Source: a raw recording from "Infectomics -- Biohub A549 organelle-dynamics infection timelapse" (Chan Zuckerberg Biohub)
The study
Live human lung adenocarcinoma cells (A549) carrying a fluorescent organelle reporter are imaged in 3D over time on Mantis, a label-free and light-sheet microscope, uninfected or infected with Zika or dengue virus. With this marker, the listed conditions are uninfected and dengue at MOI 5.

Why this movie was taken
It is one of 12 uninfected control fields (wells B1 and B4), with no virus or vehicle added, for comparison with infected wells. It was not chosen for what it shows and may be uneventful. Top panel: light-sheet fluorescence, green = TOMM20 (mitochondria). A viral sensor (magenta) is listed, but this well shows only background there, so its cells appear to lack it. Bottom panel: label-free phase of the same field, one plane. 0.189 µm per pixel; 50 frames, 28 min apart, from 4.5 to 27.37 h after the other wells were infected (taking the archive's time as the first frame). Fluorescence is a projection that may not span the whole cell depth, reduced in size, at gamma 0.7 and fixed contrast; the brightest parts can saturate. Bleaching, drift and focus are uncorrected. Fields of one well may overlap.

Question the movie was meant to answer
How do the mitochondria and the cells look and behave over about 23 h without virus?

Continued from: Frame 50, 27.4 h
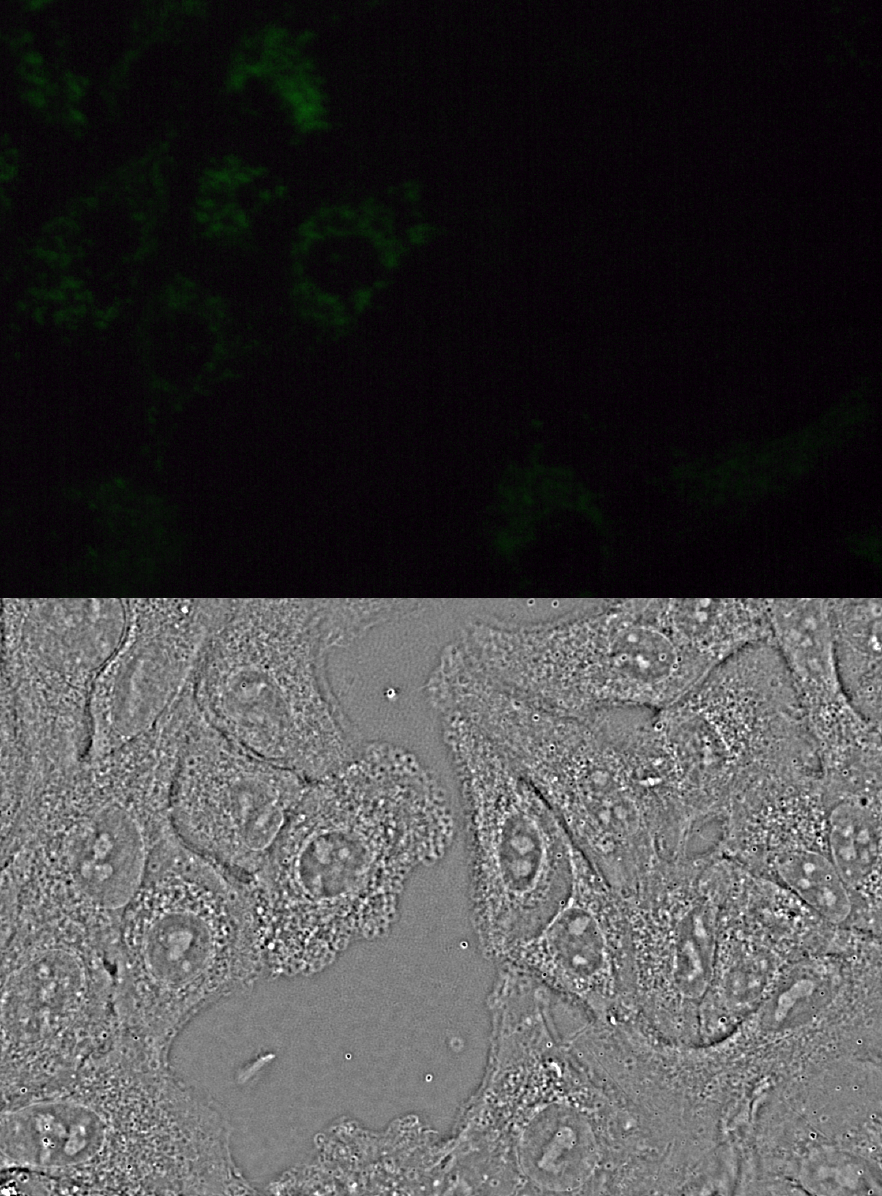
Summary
A549 cells attach, migrate and divide as flat islands, and their TOMM20-marked mitochondria are redistributed as cell shape and cytoskeleton change. At 4.5 h the brightly labelled cells kept dense perinuclear networks with tubules thinning outward. Cells spread and joined across islands by about 5.4 h, and by 27.4 h they had filled much of the open substrate.

About nine divisions occurred within the field, at 9.6, 15.2, 16.2, 16.6 (two), 22.2, 24.6, 25.0 (pairing uncertain) and 26.9 h; three more were probable at the edges (near 11 h, twice, and 14.8 h). Most cells rounded, cleaved and flattened within one to two hours. Mitochondria were short and scattered in the labelled spheres at 9.2 and 15.7 h, and tubules returned in daughters. Before the 15.2 h division, long threads became short pieces between two frames.

Between divisions, mitochondria shifted among crescents, rings and caps over hours, probably through microtubule transport and changes in cell shape. One cell kept mostly short mitochondria after its probable mitosis near 11 h, and one daughter contracted about every 2.2 h from 16.6 h.

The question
The movie answers this partly. Without virus, cells remained adherent, motile and proliferative, and no clear death was seen. Most labelled cells kept tubular perinuclear networks (4.5, 12.4, 17.1 and 23.6 h), but crescents, rings, temporary mitotic fragmentation and one lasting fragmented state all occurred. Two other fields of this well also show crescents, and several of their bright cells carry short, rounded mitochondria at 25.5 h where tubules were common at 11 h. Comparisons with dengue should therefore account for mitosis, crowding, time in imaging and cell-to-cell variation; fragmentation or contraction in a single cell does not indicate infection. Dengue is reported to elongate mitochondria instead (PMC8540793).

The limits are substantial. Few cells express much reporter, 28 min sampling misses individual fusion and fission events, and the projection may omit depth. Fluorescence at 25.0 h is blurred and at 27.4 h too dim to judge morphology, as in the other fields, so both are imaging faults. Fields of one well are not independent and cannot give normal frequencies.

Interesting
1. The left island's sisters formed mitochondrial caps facing away from each other at 17.1 h and kept them until nearly four hours after cleavage. Mitochondria may follow centrosomes left at the old spindle poles. The pattern is clear in this pair, the cause is a guess. Centrosome and microtubule labels, with brief nocodazole after cleavage, would test it.

2. The edge-cut cell kept short, rounded mitochondria (clear at 17.1 and 23.6 h, and mostly short where resolvable from 12.4 h), yet survived and moved them around its nucleus. This could be incomplete recovery of fusion after its probable mitosis, tolerated stress, or the effect of long imaging or culture suggested by similar cells in the other fields. The persistence is fairly certain, the cause unknown. Membrane-potential dye, photoactivation assays of fusion, Drp1 inhibition and a well imaged only at the end could separate these.

3. The left island's outer daughter became thick, granular and scalloped at 16.6, 18.5–19.0, 21.3–21.8, 23.2–24.1, 25.5–26.0 and 27.4 h, flattening in between without dividing. Neighbouring margins lack this rhythm, so it belongs to the cell rather than to focus. It suggests slow cyclic actomyosin contraction; in endothelial cells, excitable Rho signalling with delayed myosin II feedback drives protrusion–retraction cycles, but over minutes (PMC11378911), so another slow step would be needed. The repetition is clear, the mechanism a guess, and osmotic or stress responses are alternatives. Faster imaging with myosin II and RhoA reporters, plus ROCK inhibition, would test it.

